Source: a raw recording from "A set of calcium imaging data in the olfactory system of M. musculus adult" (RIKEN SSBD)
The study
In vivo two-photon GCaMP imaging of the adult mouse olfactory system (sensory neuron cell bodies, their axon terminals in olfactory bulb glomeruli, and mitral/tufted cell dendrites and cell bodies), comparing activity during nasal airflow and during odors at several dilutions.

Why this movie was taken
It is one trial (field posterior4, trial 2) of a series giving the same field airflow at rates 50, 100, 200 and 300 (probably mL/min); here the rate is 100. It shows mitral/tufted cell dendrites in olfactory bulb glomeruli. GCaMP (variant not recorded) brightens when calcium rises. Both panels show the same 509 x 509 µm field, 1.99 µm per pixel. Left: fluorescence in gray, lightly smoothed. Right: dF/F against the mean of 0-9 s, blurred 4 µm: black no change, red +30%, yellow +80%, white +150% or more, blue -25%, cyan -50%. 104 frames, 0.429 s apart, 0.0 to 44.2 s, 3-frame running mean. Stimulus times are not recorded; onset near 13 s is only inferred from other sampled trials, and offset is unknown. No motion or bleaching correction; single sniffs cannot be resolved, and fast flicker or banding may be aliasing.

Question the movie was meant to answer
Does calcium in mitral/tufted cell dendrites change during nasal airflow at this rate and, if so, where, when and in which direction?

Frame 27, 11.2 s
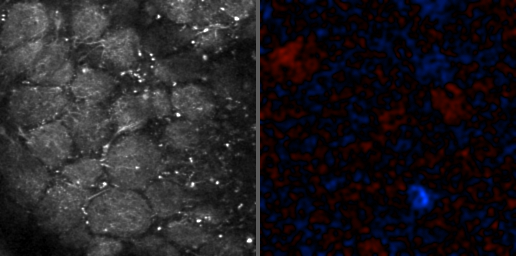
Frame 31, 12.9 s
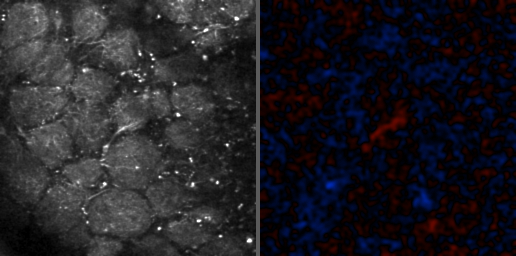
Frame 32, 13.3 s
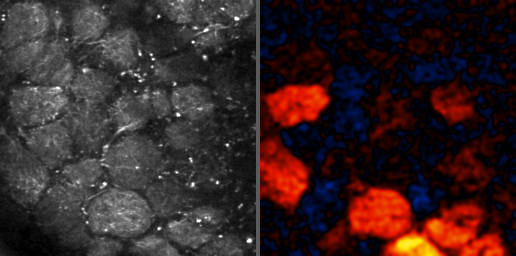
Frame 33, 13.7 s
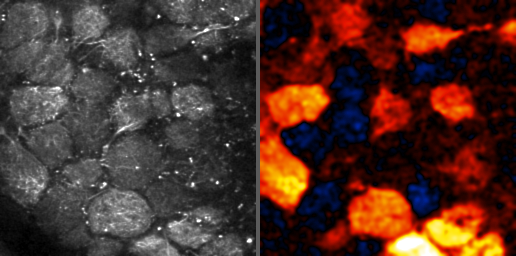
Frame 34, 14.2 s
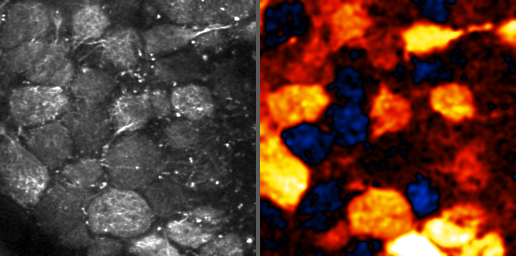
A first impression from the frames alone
One glomerulus has a core that changes sign apart from its rim, before and after airflow. Seen: a restricted patch in this tuft loses calcium at 8.6-11.2 s, before the inferred onset. During airflow the suppression covers more of the territory, then shrinks to a core inside a raised rim at 26.2-30.0 s. The core fills by 31.3-31.8 s, stays raised to about 40 s, and is again below baseline inside a partly raised rim at 42.9-44.2 s. Repeated loss in about the same place suggests a stable compartment. Established: glomeruli contain sensory and non-sensory subcompartments, and several mitral and tufted cells share each one. Inference: the core may be a few sister dendrites, or a zone of periglomerular synapses, with its own inhibitory state. It changes over tens of seconds, much slower than a sniff.

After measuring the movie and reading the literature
Part of one glomerulus switches on its own
Inside one smell-processing unit of a mouse brain, a small curled patch of nerve branches brightened and dimmed for several seconds partly independently of its surroundings in all six recordings checked, and dimmed with the rest of the unit during nasal airflow in five of them.

Two limits come first. Cell identity and cause cannot be tested in one plane without sparse labelling, and everything here is one glomerulus in one field. One part of the reader's claim also failed: the core is not held below its inactive level inside an active rim.

The core itself is real. I drew it from 8-12 s of the main movie and applied it unchanged. Before the inferred airflow it dimmed by about a fifth while its rim held steady. That value is favoured by selection, so the other trials are the fair test. In 6 of 6 trials the core diverged from its rim more than any of 17 matched regions elsewhere, and each trial's fluctuation map matched the other five (r 0.84-0.89). The map is a curled filament. Against displaced masks the result was weaker in two trials (1 and 6 of 504 matched it), and in those same trials the rim explained about half of the core's variation. Independence is therefore partial.

Core peaks before airflow came at a different time in most trials and lasted about 5-12 s, so they look spontaneous. During airflow the core fell with the tuft in 5 of 6 trials; at the lowest flow, 50_2, it did not. One trial had a clear core event during airflow.

The ring at 26-30 s comes from the reference period, when the core happened to be active. Against 9-12 s the core is up 29% and the rim 24%. The ring was clear in only 2 of 6 trials, and its strength ranked with baseline core activity (the two share a term).

Image shifts were 0.2 pixel or less. The 1.3 s running mean could hide short events but not create these. A single optical section could mix in a process from another depth.

The best explanation, inferred, is one or a few mitral or tufted cells with branches in this core and their own active periods. A process from elsewhere or a local inhibitory zone remains possible; nothing here measures inhibition.

The source paper could not be read. Long bursts, asynchronous even in adjacent mitral cells, are known in rats (PMC4254087), so independent slow states are not new. What is left as new is a repeatable dendritic patch carrying such a state inside one glomerulus, against a report of uniform resting activity within glomeruli (PMC13116878). The search was limited.

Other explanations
1. Periglomerular or synaptic compartment with its own inhibitory state (the reader's alternative). For: glomerular subcompartments are established knowledge; a local input change could produce the same trace. Against: the feature is a curled filament; nothing here measures inhibition. About 0.15, untested.

2. Process of another glomerulus or an external tufted cell crossing or overlying this tuft. For: an optical section mixes depths; 's' and 'c3' contain fluctuating elements that look like somata or processes. Against: the core also shares the airflow fall (5 of 6) and later rise. About 0.2, untestable in one plane.

3. Motion, focus, moving structure. Against: shifts <=0.2 px, stable detail through 8-12 s, same map in 6 of 6 trials, steady adjacent rim. Small axial shifts confined to this spot cannot be fully excluded. About 0.03.

4. Noise or blur. <0.01.

5. Core simply a brighter copy of one whole-tuft signal. Against: rim explains only 4-51% of pre-onset core variance. For: 47-51% in 100_4 and 200_3, so independence is partial.

6. Display baseline: explains the low core in a raised rim at 26-30 and 43-44 s, about 0.9 for that part; cannot explain the pre-onset core events.

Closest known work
Nearest, PMC4254087 (opened passages): mitral cells of urethane-anaesthetised rats fire spontaneous long bursts, asynchronous in 4 of 4 pairs recorded on one electrode; cites membrane bistability (Heyward 2001). Same: neighbouring output cells with independent slow active states. Differs: spikes in rat, bursts of about 27-300 s (here about 5-12 s), shared glomerulus not shown, no dendritic map. Left as new: a reproducible dendritic subregion inside one glomerulus carrying such a state, in one example.

PMC13116878 (opened passages): basal activity similar within each glomerulus in awake mice ('functional unity'). This goes against generalising the present case; labels there were mixed.

PMC5890244 (opened passages): sister M/T cells respond differently to most odors. Differs: odor-evoked spikes.

PMC6597857 (opened passages): M/T baseline can fluctuate over a trial and clean-air inhalation can suppress it. No intraglomerular map.

PMC8982644 (opened passages): mitral bursts in slices; background.

PMC8127944 (opened passages): says heterogeneity among M/T cells in a glomerulus was not examined.

PMC7244196 (abstract only): infra-slow mitral ensembles, accessory bulb.

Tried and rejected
Rejected: whole-field motion/focus; noise; core inhibited inside an active rim after airflow; fixed timing to the inferred onset; linked soma or remote dendrite, none convincing.

Against my reading:
- Displaced masks matched or beat the target in 6 of 504 positions for 100_4 and 1 of 504 for 200_3.
- In 100_4 and 200_3 the rim explains about half of the pre-onset core variance.
- 50_2: no airflow fall (-2%), negative core weights, no pre-onset high run by the call-15 rule and more excess variation in airflow than before (0.013 vs 0.009).
- Airflow silence is incomplete: a peak at 18.4 s in 100_3 passes the event threshold (1 of 6 trials); smaller bumps appear in 100_2.
- After airflow the main-trial core map fits other trials less well (r 0.22-0.77).
- In a hand ROI 's' an independent element is as strong in the PC analysis, and weaker ones occur in 'c3' and 'LL'. So the field has other independent elements; 's' and 'c3' look compact.
- Two event rules give different durations.

Processing: the 3-frame (1.3 s) running mean smooths edges and can hide short events, but cannot create 5-12 s changes in one patch. Video gamma, compression and detector offset make percentages approximate. One optical plane mixes depths. No raw data were available.

